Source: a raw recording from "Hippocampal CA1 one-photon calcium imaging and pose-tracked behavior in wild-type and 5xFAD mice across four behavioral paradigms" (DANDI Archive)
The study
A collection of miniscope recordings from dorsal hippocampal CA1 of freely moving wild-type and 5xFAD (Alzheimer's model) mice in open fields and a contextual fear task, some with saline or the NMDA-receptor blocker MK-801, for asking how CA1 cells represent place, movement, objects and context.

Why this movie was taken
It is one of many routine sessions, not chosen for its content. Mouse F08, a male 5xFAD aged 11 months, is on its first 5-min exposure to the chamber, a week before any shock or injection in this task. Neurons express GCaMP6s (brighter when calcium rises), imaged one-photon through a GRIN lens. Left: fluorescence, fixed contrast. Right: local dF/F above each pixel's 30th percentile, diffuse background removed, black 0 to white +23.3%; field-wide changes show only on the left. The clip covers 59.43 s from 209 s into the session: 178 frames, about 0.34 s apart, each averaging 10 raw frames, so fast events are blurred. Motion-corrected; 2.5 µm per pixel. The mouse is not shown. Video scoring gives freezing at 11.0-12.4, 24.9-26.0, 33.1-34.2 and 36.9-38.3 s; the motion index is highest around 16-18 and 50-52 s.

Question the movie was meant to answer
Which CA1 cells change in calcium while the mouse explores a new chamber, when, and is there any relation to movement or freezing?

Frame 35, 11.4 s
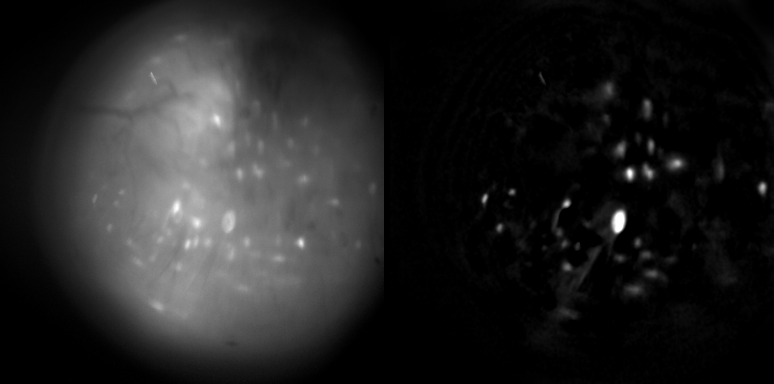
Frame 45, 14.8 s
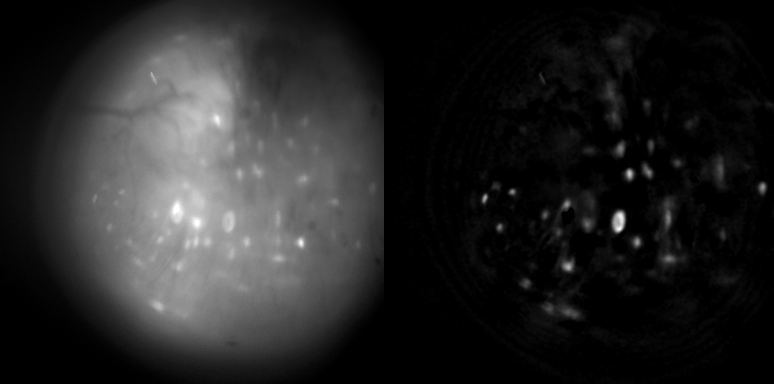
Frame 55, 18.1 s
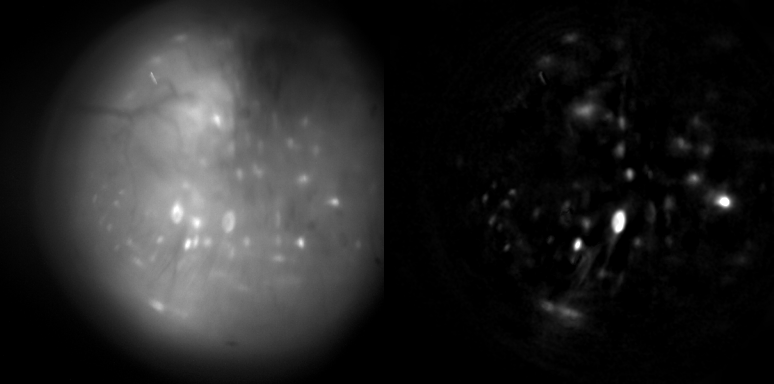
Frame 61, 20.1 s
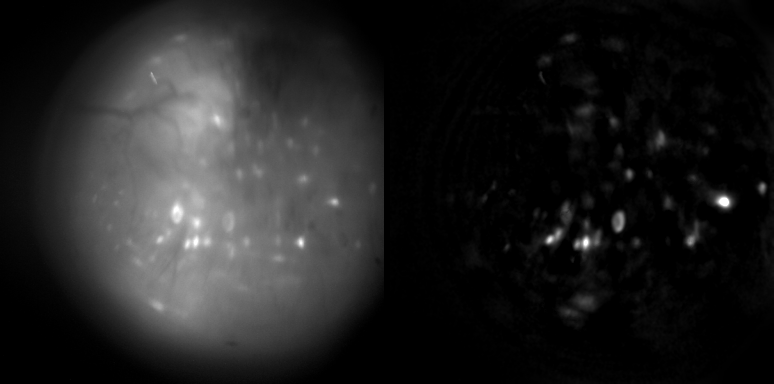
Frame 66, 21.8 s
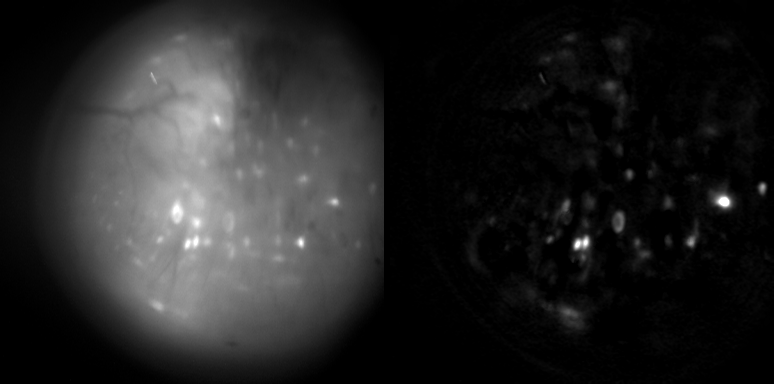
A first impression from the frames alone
One cell is quiet in all four freezes and bursts within about 0.5-2 s of each one ending. Seen across the notes and frames: the spindle-shaped cell is silent, weak or fading in every scored freeze. Its next activity starts near 14.4 s (freeze ended 12.4), 26.5 s (ended 26.0), 35.6-35.9 s (ended 34.2) and 39.6 s (ended 38.3). The notes treated these bursts singly; together they suggest suppression during immobility followed by firing when movement restarts. Inference: locomotion-gated or disinhibited input could do this, whether the cell is pyramidal or an interneuron. It also bursts at 28.5, 30.6, 46.3, 55.4 and 59.1 s with no recent freeze, and it is one of about 45 cells, picked after the fact, so chance remains serious.

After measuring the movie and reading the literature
One hippocampal cell silent during freezing, active afterwards
In one minute of recording, one hippocampal cell started no calcium rise in 4 of 4 brief freezes and rose 0.2 to 2 seconds after 4 of 4 ended, but only 4 of its 13 rises follow a freeze, and picking the best of 70 candidates would give such a match about one time in ten.

The tests that would decide the claim, alignment over the whole session and a control for position, cannot be run on this clip, and correction for choosing one cell in 70 came out against it.

The reader's description is nonetheless accurate. The spindle-shaped cell is real: successive rises image the same soma, and the clearest also show its process. On the unprocessed panel 0 of its 13 rises begin in the four freezes, and 4 of 4 freeze ends are followed by a rise, first seen after 2.04, 0.19, 1.06 and 0.31 s. Quiet is relative: two freezes hold the fading end of earlier activity, and before the first the cell had begun no rise for over 6 s.

The match is less striking than it looks. The cell rises every 4-5 s, and 9 of 13 rises follow no recent freeze. Placing freezes at random gives p of about 0.013-0.023 for this cell with windows of 2.1-2.5 s, but 3 of 4 and p=0.05-0.07 with 1.7-2.0 s. Across 70 ROIs a perfect match somewhere has probability 0.09-0.17. Marking onsets one frame earlier puts one inside a freeze, so averaging to 0.34 s frames matters. Ten of 25 active ROIs also start nothing in freezes.

The mechanism, suppression while immobile and firing when movement restarts, is untested. Rises and level show no significant relation to the motion index, and no rise begins at 16-22 s or 50-54 s, both vigorous. Place, heading or state could do as well.

A field-wide effect is better supported but also not new in kind. Whole-field fluorescence is 6.9% lower in these freezes (p=0.006), lower in F08's later session (p=0.006) and in F04 (p=0.03), with the same sign but no significance in three others. Recovery after freezing reached significance in the same three; in F26 the slope ran slightly the other way. This signal may mix neuropil calcium, blood flow and focus. Across cells, rises were rarer in freezing in 2 of 5 other movies, but more frequent afterwards in only 1 of 5, with two going the other way, and the main movie's other cells show no excess after freezing. The spindle cell's coupling to the field-wide signal is only 9th of 70 and not significant outside freeze windows (p=0.055).

Mobility-dependent CA1 activity in a novel arena is published (PMC9744181), as is higher activity in locomotion than rest (PMC11501041). The record does not report this cell, and no source paper was found.

Verdict: an accurate observation of one cell, chosen after the fact, best read as ordinary state- or place-related firing plus selection.

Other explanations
Overlapping, not exclusive.
1) Pure chance plus selection, no state effect in this cell (about 40%; included in the best reading): FOR family-wise p 0.09-0.17, four short freezes totalling 5 s, score depends on one frame; AGAINST single-cell p about 0.013 and lower level in freezes.
2) Place or heading field where walking resumes (about 20%): FOR no rise begins at 16-22 s or 50-54 s despite vigorous movement; no position data, untested.
3) Specific freeze-offset or movement-restart cell (about 5%): FOR 4 of 4 ends; AGAINST 9 of 13 rises follow no recent freeze and latency spreads 0.2-2.0 s.
4) Interneuron with locomotor or arousal drive (about 10%): FOR spindle soma, frequent rises; AGAINST no speed relation, and a CAG promoter does not identify cell type.
5) Artefact (under 5%): soma and process recur in rise images.
Processing: projecting does not apply (single plane, though out-of-focus light mixes in). Averaging 10 raw frames blurs onsets by up to 0.34 s, enough to move the score between 3 and 4 of 4. The 30th-percentile cut makes low signal look black on the right panel, but the left-panel trace has no such cut. The 59 s excerpt leaves four freezes and is itself a source of chance matches.

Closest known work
Nearest: PMC9744181 (opened at passages): miniscope, dorsal CA1, novel open field; 88% of WT and 63% of GRov neurons mobility-sensitive by amplitude, 59% and 53% by event rate; high-mobility cells outnumber low-mobility ones. Same: CA1 calcium depends on mobility in a new arena. Differs: 5 cm/s threshold, no freeze-end alignment in passages read, not 5xFAD. What is left as new: only the alignment of one cell to four freeze ends, which does not survive selection.
PMC11501041 (opened at passages): head-fixed; pyramidal cells and interneurons both rise from rest to locomotion. Differs: treadmill, no freezing.
PMC6428725 (opened at passages): CA1 oriens interneurons, dendritic and somatic calcium compared between locomotion and immobility. Differs: head-fixed, identified interneurons.
PMC12405281 (opened at passages): 5xFAD CA1 miniscope in fear conditioning; no per-bout alignment in passages seen.
PMC9897731 (abstract only): striatal tail cells respond to movement starting after freezing; other region, learned fear.
PMC13400744 (abstract only): behaviourally modulated CA1 place cells in immobility.

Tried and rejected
Motion or focus artefact: rejected by rise images. Right-panel clipping making false silence: rejected by the left-panel trace. Simple speed gating: not supported. Tracking into S3: registration too uncertain, no conclusion. A first rerun of the family-wise test marked onsets one frame early; corrected in a check, both reported. My earlier link between this cell and the field-wide signal is weakened: p=0.055 outside freeze windows, 9th of 70. Other ROIs meeting 4 of 4 with none in freezes: 0.

